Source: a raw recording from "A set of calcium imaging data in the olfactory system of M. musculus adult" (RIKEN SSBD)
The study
In vivo two-photon GCaMP imaging of the adult mouse olfactory system (sensory neuron cell bodies, their axon terminals in glomeruli, and mitral/tufted cells), comparing activity during nasal airflow and during odors at several dilutions.

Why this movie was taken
It is one of many recordings in an odor-mixture concentration series, made under periodic or continuous airflow. Here, in the olfactory bulb of a living mouse, mitral/tufted cells (dendrites in glomeruli, inferred) express GCaMP (variant not recorded; brighter when calcium rises). Odor: amyl acetate + valeraldehyde 'AAval' 1:100000, from the file label; proportions unknown. Airflow: one artificial sniff per 0.6 s, inferred. Odor onset about 48 s (first of six presentations) is inferred from signals in sampled trials, not recorded; its end is not given. Both panels show the same 509 x 24 µm strip, 0.66 µm per pixel. Top: fluorescence, gray, lightly smoothed. Bottom: dF/F against the mean of 41-46 s, 4 µm blur: black no change, red +30%, yellow +80%, white +150% or more, blue -25%, cyan -50%. 188 frames, 0.106 s apart, each the mean of 3 scans, cover 41.0-60.8 s of a 315 s recording. No motion or bleaching correction; detector offset not subtracted.

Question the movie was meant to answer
Does fluorescence in this strip change with the sniff cycle or around the inferred odor time, and if so where, when and in which direction?

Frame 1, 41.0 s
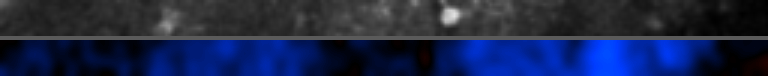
Mitral and tufted cells, the output neurons of the olfactory bulb, are being filmed through their GCaMP, which brightens as calcium enters during synaptic excitation and spiking. Each typically sends its apical dendrite into one glomerulus, where axons of sensory neurons expressing a single odorant receptor release glutamate, while local interneurons inhibit and shape the response. In other work, airflow alone can drive this pathway, because some sensory neurons respond to mechanical force as well as odorants, so calcium can follow each sniff. The experiment asks how that airflow rhythm, here probably one artificial sniff per 0.6 s, interacts with a very dilute amyl acetate and valeraldehyde mixture expected near 48 s.

No odor should be present yet. Diffuse, dim fluorescence fits dendritic neuropil, and the compact bright body, roughly 12 µm across, is probably a soma. Calcium is already uneven: a broad territory beside that body lies below the 41-46 s mean, reaching about a quarter below in one patch, while neighboring stretches sit close to it. Because that mean spans several sniffs, these dendrites are probably in a trough between airflow-driven rises, in glomerulus-sized domains. A single frame cannot exclude slow drift or tissue movement; repeated rises at the sniff interval would support the trough reading.

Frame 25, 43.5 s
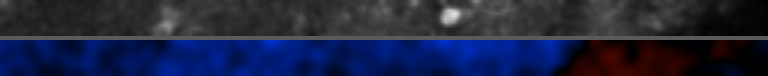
Before any odor is expected, mitral and tufted cell calcium rises and falls about every 0.6 s, supporting the trough reading and arguing against slow drift. Dendrites just beyond the soma bottom out near 41.1, 41.6, 42.3, 42.9 and 43.5 s and rise above the mean after every trough but the last, which is only beginning to lift. The territory that was lowest at 41.0 s swings, on average, from about 20% below the mean to 20% above it. One rise per expected artificial sniff fits airflow-driven sensory input.

The territories are offset in time, and that far territory leads: it crests first, dendrites just beyond the soma follow within about 0.1 s, and the patch before the soma comes last, up to roughly 0.25 s later. So it is already slightly above the mean now while the rest is low, and had already fallen at 42.7 s while the others were still at or above the mean. Glomeruli probably differ in receptor input or local inhibition. The soma stays in place, and this phase offset argues against uniform tissue movement, though not local pulsation.

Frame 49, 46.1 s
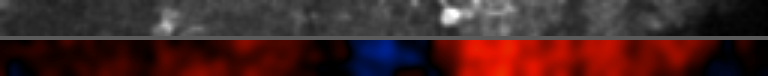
Mitral and tufted cell calcium keeps pulsing once per 0.6 s, with no odor expected yet. The far territory and the dendrites just beyond the soma swing most: the former falls to about 20% below the mean (30% at its deepest) by 45.2 s and is 15% above it at 46.1 s, when the latter reach about +25%. Troughs fall near 44.1, 44.7, 45.2 and 45.9 s, so the sniff rhythm is followed cycle by cycle.

At least three territories follow different time courses. The far territory rises first, dendrites just beyond the soma peak about 0.06 s later, and the patch before the soma comes late: it was up at 44.0 s while its neighbors were low. That patch also varies between cycles, and it stays below the mean through the pulse at 46.0-46.2 s. Distinct receptor inputs and local inhibition could set the delays; the skipped pulse may also be spontaneous, because in companion recordings under continuous airflow this patch fluctuates irregularly when its neighbors are quiet. The soma changes less than the neuropil just beyond it, perhaps because its larger volume dilutes calcium entry.

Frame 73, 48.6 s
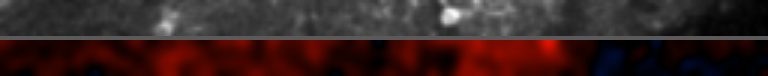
Airflow-driven calcium pulses in the mitral and tufted cells continue past the inferred odor time without a distinguishable odor response. Calcium fell below the 41-46 s mean across nearly the whole strip at 48.2-48.3 s, most deeply in the far territory and then in the dendrites just beyond the soma. By 48.6 s dendrites around and before the soma are about 5-13% above it, while the far territory has already passed its crest (about +20% at 48.4 s) and is back at the mean. These levels lie within the earlier range.

The far territory again rises first, as at 47.8 s, and dendrites just beyond the soma follow. The intermediate dendrites, farther before the soma, make their strongest pulse so far, about +20% at 47.4 s. The patch before the soma is irregular: it stays up alone at 46.9 s, largely skips the 47.3 s pulse, then rises with the early groups at 47.9 s. Repeated local delays fit glomerulus-specific input and inhibition, but this patch must also have variable or spontaneous drive. The dilute mixture may not have reached the receptors yet, or its effect may be smaller than the cycle-to-cycle variation.

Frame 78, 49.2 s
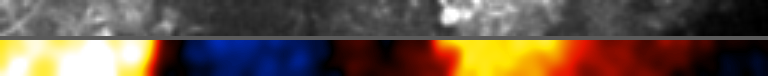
Two groups of mitral and tufted cell dendrites now respond far beyond their airflow rhythm, probably the first odor-driven response. All territories fell into a shared trough by 48.8 s, about 0.6 s after the last one. By 48.9 s calcium had jumped in the dendrites just beyond the soma, which peak near +90% at 49.0 s, and about 0.1 s later in the field farthest before the soma, which reaches about +135% by 49.2 s. Their earlier pulses peaked near +20-25% and only +8%, so the strongest odor responder was the one least driven by airflow. The rise starts with the airflow upstroke, although a pulsed odor supply could give the same timing. Fine processes emerge as calcium fills them, sharp borders fit separate glomeruli, and the soma rises to about +40%.

The far territory peaks near +20% at 49.0 s and is already falling, so it keeps its ordinary pulse and early timing. The intermediate dendrites pulse only from about 18% to 9% below the mean, roughly 20 points short of their usual crest, suggesting lateral inhibition; the patch before the soma pulses normally. Because odor onset was inferred from such signals, its timing is not independent proof.

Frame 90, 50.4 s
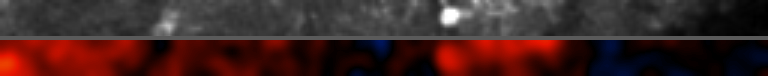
The odor-like response runs through two strong pulses and a weaker third, and the two responding groups code it differently. Dendrites just beyond the soma fall to about +10% at 49.4 s, return to above +80% by 49.6-49.7 s, drop near baseline at 50.0 s and rise once more to only +45% at 50.2 s. The field farthest before the soma stays near +75% between pulses, peaks again around +135% at 49.8 s, then sinks to about +15% by 50.4 s. The other group's fast falls suggest slow GCaMP decay is not the whole explanation; continued firing or glutamate release probably contributes. The pulsing need not come from sniffs alone, because companion recordings under continuous airflow show the same two strong peaks about 0.6 s apart in both groups, so the odor itself may arrive in pulses.

The intermediate dendrites keep pulsing but at a lowered level, from about 20% below the mean to only 5% below at 49.8 s, and rise above it at 50.3 s as the strong response wanes. This favors lateral inhibition over a delayed pulse, though reduced receptor input remains possible. The patch nearest the soma is little affected. Fading could reflect odor ending or adaptation. The far territory keeps pulsing at near-baseline amplitudes.

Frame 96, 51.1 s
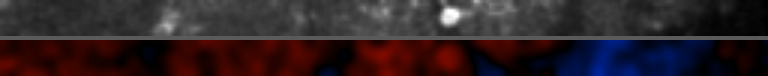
The mitral and tufted cells are back in their airflow rhythm, and one full sniff is resolved. A shared trough at 50.6 s, three 0.6 s cycles after the one at 48.8 s, takes the far territory to about 23% below the mean (30% at its deepest). That territory recovers within about 0.1 s and peaks near +20% at 50.8 s with the dendrites just beyond the soma close behind. The intermediate dendrites crest at 51.0 s, and the patch before the soma last, at 51.0-51.1 s, when the far territory is already low. Sensory input arrival and local inhibition could both set the roughly 0.2 s spread.

The intermediate dendrites, held low during the strong response, pulse normally again, consistent with released lateral inhibition. The strongest odor responder has lost its large pulses but stays just above the mean through the trough, suggesting residual calcium or firing. The soma, too, only falls to about the mean at 50.6 s, where earlier troughs took it 10-20% below, and then reaches nearly +20%. Calcium from the odor response therefore probably lingers there, cleared slowly from its larger volume.

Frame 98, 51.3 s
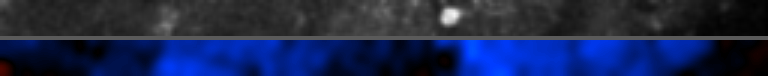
The mitral and tufted cells are between airflow pulses, and their dendrites lose calcium in roughly the order they gained it. The far territory, already falling at 51.1 s, bottoms near 18% below the mean at 51.2 s and has begun to recover by 51.3 s. Dendrites just beyond the soma drop from about the mean to 22% below by 51.3 s, and the intermediate dendrites fall from about 6% above it to 16% below. The late patch before the soma declines least, ending about 5% below the mean. This trough comes about 0.6 s after the last, as the sniff rhythm predicts. Glutamate release probably ebbs while calcium is extruded and local inhibition cuts firing.

The odor responders now differ from the soma: dendrites just beyond it keep no excess calcium, perhaps helped by inhibition, and the farthest field sits only slightly above its usual trough. The soma falls only to about 5% below the mean, where airflow troughs before the odor-like response took it 10-20% below. It is therefore still retaining some calcium roughly a second after the strong pulses, rather than merely lagging its dendrites.

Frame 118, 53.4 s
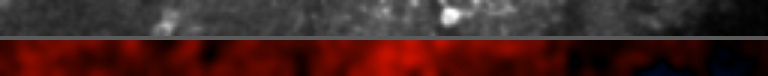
The mitral and tufted cells keep following the airflow, with no second odor-like surge: the strongest pulses reach only about 15-20% above the mean, as before the odor. Troughs at 51.3 and 53.1 s lie three 0.6 s cycles apart, with two more between them, and the patch before the soma is high while the far territory is back near the mean at both 51.6 and 53.4 s. Early in the pulse the order reverses: at 52.0 s the far territory is strongly up while that patch is still slightly low. Such repeatable delays probably reflect glomerulus-specific input timing and inhibition. The patch is already up at 52.6 s while the far territory is still high, so its delay varies between cycles.

The soma's troughs deepen over these cycles, from near the mean to about 8% below at 53.1 s, as if calcium left from the odor response were draining over a few seconds; it also lags its neighboring dendrites slightly within each pulse. The farthest field dips about 5% at 53.1 s, close to the small dips it made before the odor, so little residual odor activity remains there.

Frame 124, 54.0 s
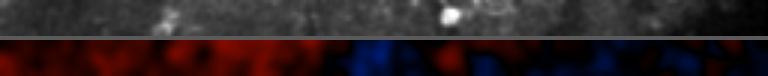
The mitral and tufted cells complete another airflow cycle, but the patch before the soma largely skips its pulse. After 53.4 s the far territory and the dendrites just beyond the soma lose calcium first, while the patch is still slightly up. By 53.6 s the far territory is about 22% low. It then swings to roughly +18% by 53.8 s, with dendrites just beyond the soma following and the intermediate dendrites cresting near +15% at 53.9 s. The patch reaches its own low, about 10% down, at 53.7 s, regains only the mean, then slips again to about 5% low by 54.0 s, although it had reached about +16% one cycle earlier. Local inhibition recruited by neighboring glomeruli may have suppressed it, its input may have been weak, or its own spontaneous activity may have dipped.

The soma stays near +8% at 54.0 s as adjacent dendrites fall to the mean, again showing its small lag. It sank to about 11% below the mean at 53.7 s, so most of its leftover odor-period calcium has now cleared. The farthest field's dip, about 7%, is its ordinary one.

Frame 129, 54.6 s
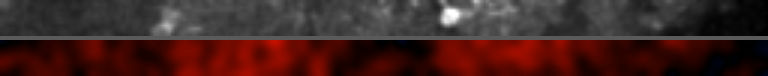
The mitral and tufted cells complete another airflow cycle, again led by the far territory. Calcium falls across nearly the whole strip to a trough at 54.2 s, 0.6 s after the last one, with dendrites just beyond the soma about 27% low and the far territory about 22% low. By 54.3 s the far territory is already about 12% up while dendrites just beyond the soma remain about 11% low. They follow at 54.4 s, and the intermediate dendrites reach about +14% at 54.6 s as the far territory declines. The sharp border during this rise fits a separate glomerulus receiving earlier, synchronous receptor input.

The patch before the soma barely reached the mean before this trough, supporting a skipped pulse. It stays low while its neighbors rise, reaching only about 4% above the mean by 54.6 s; local inhibition, late input or a spontaneous lull could explain this. The soma again loses calcium later than adjacent dendrites. No odor-sized surge appears.

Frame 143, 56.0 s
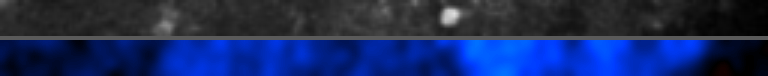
The mitral and tufted cells run through two more airflow cycles without an odor-sized surge, and the patch before the soma regains its late pulses. Nearly all dendrites are low at 54.8-54.9, 55.4 and 56.0 s, one 0.6 s sniff apart, with those just beyond the soma falling about 22-27% and the far territory about 21% below the mean. In the first pulse the same two groups reach roughly 15-20% above it at 55.1 s and have dropped below it by 55.3 s, while the patch stays modestly up. The far territory is back at the mean by 55.5 s while its neighbors remain low, keeping its lead.

At 55.8 s the patch and intermediate dendrites are about 10% up as the far territory has already slipped slightly below the mean. The patch's earlier weak pulse therefore looks like brief inhibition or variable drive rather than lost input. The soma again stays near the mean at 54.8 s beside depleted dendrites, consistent with its slower calcium clearance.

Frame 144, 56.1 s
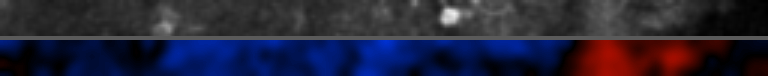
The far territory starts the next airflow pulse ahead of the other mitral and tufted cell dendrites. Within 0.1 s its calcium swings from about 21% below the mean to roughly 13% above, while dendrites just beyond the soma climb from about 27% below to only 7% below. The lead matches that at 54.3 s, three 0.6 s sniffs earlier, and again stops at a sharp border. The fast rise probably reflects synchronized glutamate release from receptor axons in one early glomerulus; its neighbor receives input less than 0.1 s later, or is briefly held back by local inhibition.

The patch before the soma stays about 11-13% below the mean, not yet recovering, as expected of the latest group, and the intermediate dendrites have risen only partway, to about 10% below. The soma stays in place while neighboring territories diverge, which argues against whole-tissue movement. The farthest field remains near the mean, with no sign of a second odor response.

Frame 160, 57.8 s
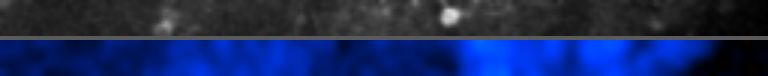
The mitral and tufted cells go through three more airflow cycles, from the trough at 56.0 s to the shared one at 57.8 s, 1.8 s later, with no second odor response. At 56.5 s the far territory and the dendrites just beyond the soma have already lost calcium while the patch before the soma is still about 10% up, so early groups also empty first. By 57.3 s the far territory is back near the mean while its neighbor remains about 16% low. By 57.5 s nearly all groups are up together, by no more than about 20%.

The patch and intermediate dendrites crest near +17% at 57.0 s, so the patch's late pulses persist after its earlier skip. Dendrites just beyond the soma swing widest, from about 27% low at 56.7 s to roughly +18% at 57.5 s and back to 25% low, probably because strong phasic receptor input is followed by rapid calcium clearance and local inhibition. The farthest field stays within about 10% of the mean, supporting its weak ordinary rhythm.

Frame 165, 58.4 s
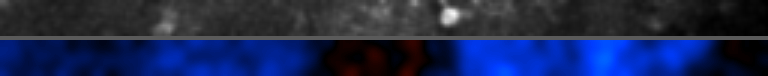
The mitral and tufted cells complete one 0.6 s airflow cycle between the troughs at 57.8 and 58.4 s, and most of the strip runs through it in sequence. By 57.9 s the far territory has swung from about 20% below the mean to 13% above, while dendrites just beyond the soma have climbed only to about the mean; both reach roughly +16% at 58.0 s. The intermediate dendrites crest near +10% at 58.0-58.2 s, and the patch before the soma at 58.3 s, when the far territory is already low.

The patch is still losing calcium at 57.9 s as its neighbors rise, so early glomeruli may inhibit it briefly, or its receptor input simply arrives later. Just beyond the soma, calcium rises in about 0.2 s but takes about 0.4 s to fall, consistent with synchronized synaptic drive followed by slower clearance and GCaMP decay. The soma remains slightly up at 58.3 s as those dendrites drop. The farthest field stays within about 10% of the mean, with no odor-sized surge.

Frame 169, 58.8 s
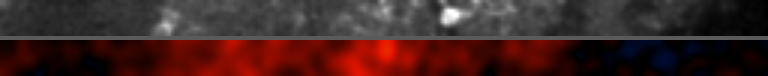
The mitral and tufted cells pass one airflow pulse across the strip in about 0.2 s, and it ends with early and late glomerular territories in different states. From the 58.4 s trough, the far territory recovers first, climbing from about 21% below the mean to 18% above by 58.6 s. Dendrites just beyond the soma are still about 22% low at 58.5 s and reach about +17% at 58.7 s with the intermediate dendrites near +15%. The patch before the soma stays about 9% low through 58.6 s, then crests near +19% at 58.8 s, when the far territory has already slipped to the mean.

The far territory loses its excess calcium within 0.2 s while its neighbor, which crested about 0.1 s later, still holds about +8%. That offset is mostly the neighbor's later start, although slightly longer input could add to it. The farthest field reaches only about +4%, so no second odor response appears.

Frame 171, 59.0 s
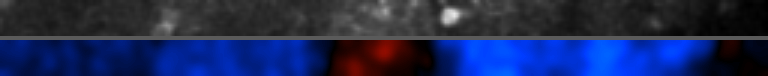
The mitral and tufted cells drop into their next airflow trough, 0.6 s after the one at 58.4 s, with the patch before the soma again last to lose its calcium. By 58.9 s the far territory is already about 15% below the mean and the intermediate dendrites have fallen from about +14% to the mean, yet the patch still holds about +17%. By 59.0 s the far territory and dendrites just beyond the soma are both about 24% low, while the patch has slipped only to about +7%. Its sharp edges fit a glomerulus with later or longer receptor input.

Dendrites just beyond the soma fall from about +8% to 24% low within 0.2 s. Calcium and the indicator can therefore clear quickly here, so these dendrites probably lose their drive soon after each airflow pulse, perhaps helped by local inhibition. The soma dims less than those dendrites, consistent with slower clearance. The farthest field dips about 9%, its ordinary trough, with no second odor response.

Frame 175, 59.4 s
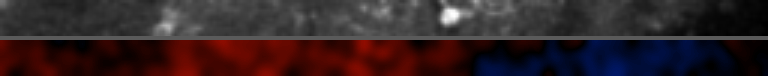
The mitral and tufted cells run through most of another airflow pulse, again led by the far territory. By 59.1 s its dendrites have gone from about 24% below the mean to 6% above, while those just beyond the soma are still roughly 16% low. By 59.2 s both are up, the far territory near +18%. The intermediate dendrites crest near +21% at 59.3 s, one of their largest airflow pulses here, as the far territory is already declining, and by 59.4 s it is about 5% low.

Dendrites just beyond the soma drop from about +13% to the mean within the last 0.1 s, a fall as fast as in the previous cycle, so they show no sustained plateau. The patch before the soma dips to about 4% below the mean at 59.1 s and is about 9% up at 59.4 s, so the brief inhibition I proposed is weak or absent here. The farthest field reaches only about +6%, with no second odor response.

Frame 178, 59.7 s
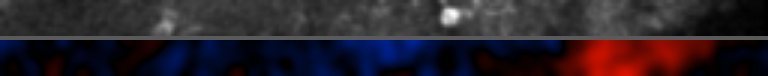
The mitral and tufted cells pass through another trough, 0.6 s after the one at 59.0 s, and the far territory again starts the next pulse. By 59.5 s it and the dendrites just beyond the soma are about 19% low and the intermediate dendrites about 7% low, while the patch before the soma is still slightly above the mean. At 59.6 s dendrites just beyond the soma bottom out near 27% low. Within 0.1 s the far territory jumps from about 19% low to +16%, its neighbor only to about the mean, probably because early receptor axons release glutamate synchronously.

The patch stays about 6% low at 59.6-59.7 s while others recover, so brief inhibition or late input is again plausible. The intermediate dendrites lost about 17 points within 0.1 s at 59.5 s, in line with their falls in other cycles. The staggered territories and the unmoving soma argue against whole-tissue movement as the source. No second odor response appears.

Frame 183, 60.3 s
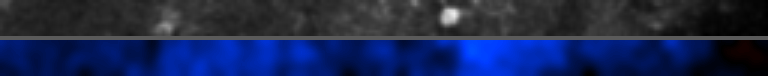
The mitral and tufted cells run one complete airflow pulse, from the trough at 59.6 s to the next at 60.2-60.3 s, and each territory keeps its place in the order. The far territory and dendrites just beyond the soma are both near +17-19% at 59.8 s, while the patch before the soma is about at the mean. That patch then jumps to about +18% by 60.0 s and nearly holds it at 60.1 s, when the far territory is already about 10% low. By 60.3 s the far territory is recovering from about 21% to 9% below the mean as dendrites just beyond the soma stay about 20% low, so the next pulse is starting there again.

The intermediate dendrites lose calcium over about 0.3 s, from about +13% to 16% low, as expected if clearance and GCaMP decay follow the end of input. The farthest field makes only a small pulse, with no second odor response.

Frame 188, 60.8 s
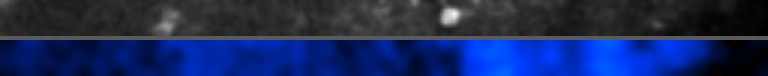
The mitral and tufted cells run one more airflow pulse, and the patch before the soma again largely skips it. Within 0.1 s of the last trough the far territory jumps from about 9% below the mean to 19% above, with dendrites just beyond the soma only near +8%. These peak at 60.5 s near +15%, and the intermediate dendrites at 60.6 s near +10%. The patch is still about 8% low at 60.4 s, reaches only about the mean at 60.6-60.7 s, then sinks with the rest by 60.8 s. It keeps its late place but gains little calcium, as around 46, 47.3 and 54 s. The early glomerulus is no more active than usual, so stronger inhibition from it is not indicated; weak receptor input or this patch's own irregular activity could explain the skip.

Across the movie, airflow drives staggered, glomerulus-sized pulses. The only odor-like surge, at 48.9-50.4 s, occupied two groups while the intermediate dendrites were held low, and left the soma raised for about three seconds. The farthest field is back to small pulses, so no lasting change beyond slow drift is evident in these dendrites.

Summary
Mitral and tufted cells receive glutamate in their glomeruli from receptor axons, while local interneurons shape their output; GCaMP reports the resulting calcium. Before any odor-like signal, their dendrites already pulsed every 0.60 s, probably because artificial airflow excites mechanosensitive or background-odor-sensitive sensory neurons (airflow sensing is known from other work [PMC12506969]). In the far territory and the dendrites just beyond the soma, each pulse took territory-average calcium from about 20-27% below the baseline mean to 15-20% above it; these are minimum estimates because detector offset was not subtracted. The far territory led, dendrites just beyond the soma followed by about 0.06 s, the intermediate dendrites and farthest field by 0.12-0.14 s, and the patch before the soma by about 0.18 s.

At 48.9-49.2 s, dendrites just beyond the soma rose to about +90% and the farthest field before the soma to +135%. Both peaked again at 49.7-49.8 s, and the former had a weaker third pulse (+45%) at 50.2 s. The intermediate dendrites stayed below the mean until about 50.2 s. By 50.6 s the shared airflow trough had returned, but the soma kept excess calcium until about 54 s. The same pulses continued to 60.8 s, although the late patch nearly skipped several, near 46.0, 47.3, 53.9 and 60.6 s.

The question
For the sniff cycle, the movie answers clearly that fluorescence rises and falls at the inferred period across most of the strip, weakest in the farthest field (about ±7%). Companion recordings under continuous airflow lack this rhythm in every territory, which supports airflow as its cause. No airflow trace confirms phase. The strip does not shift measurably in plane, but small focus changes cannot be excluded.

For odor, the answer is partial. Two groups brightened at 48.9-50.4 s and the intermediate dendrites dimmed, roughly a second after the inferred onset. The timing is circular because onset was inferred from such signals, and there is no blank. However, the same two groups responded at nearly the same time in the three companion recordings. No comparable surge followed through 60.8 s; the odor's end is unknown.

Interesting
1. Territories pulse in a repeatable order (58.4-58.8 and 59.6-60.1 s). Receptor axons may respond to airflow at different times, or inhibition may delay some glomeruli. I am confident of the order, not the cause. The late patch also fluctuates under continuous airflow, so some of its skipped pulses may be spontaneous. Recording the airflow, imaging axon terminals and mitral/tufted dendrites together, and blocking inhibition locally would separate these.

2. The intermediate dendrites kept pulsing during the surge but about 10-20 points below their usual level, then recovered by 50.3 s. This suggests lateral inhibition, with moderate confidence; in other work strong lateral inhibition comes from only a few surrounding glomeruli [PMC6367436]. The dip repeats in the other periodic-airflow recording and is only about 5-7% under continuous airflow, as if inhibition mainly cancels airflow-driven activity. Reduced receptor input could mimic it. Blanks, terminal imaging and GABA receptor blockade would test it.

3. The two responders differed: dendrites just beyond the soma fell to about +10% between pulses, whereas the farthest field stayed near +75%. Both the double peak and this difference persist under continuous airflow, so the pulsing is not simply the sniff rhythm; the odor may be delivered in pulses that one group follows and the other sustains. I am confident of the difference but not whether it is input or cell type. An odor-concentration trace, single odorants and terminal glutamate imaging would help.

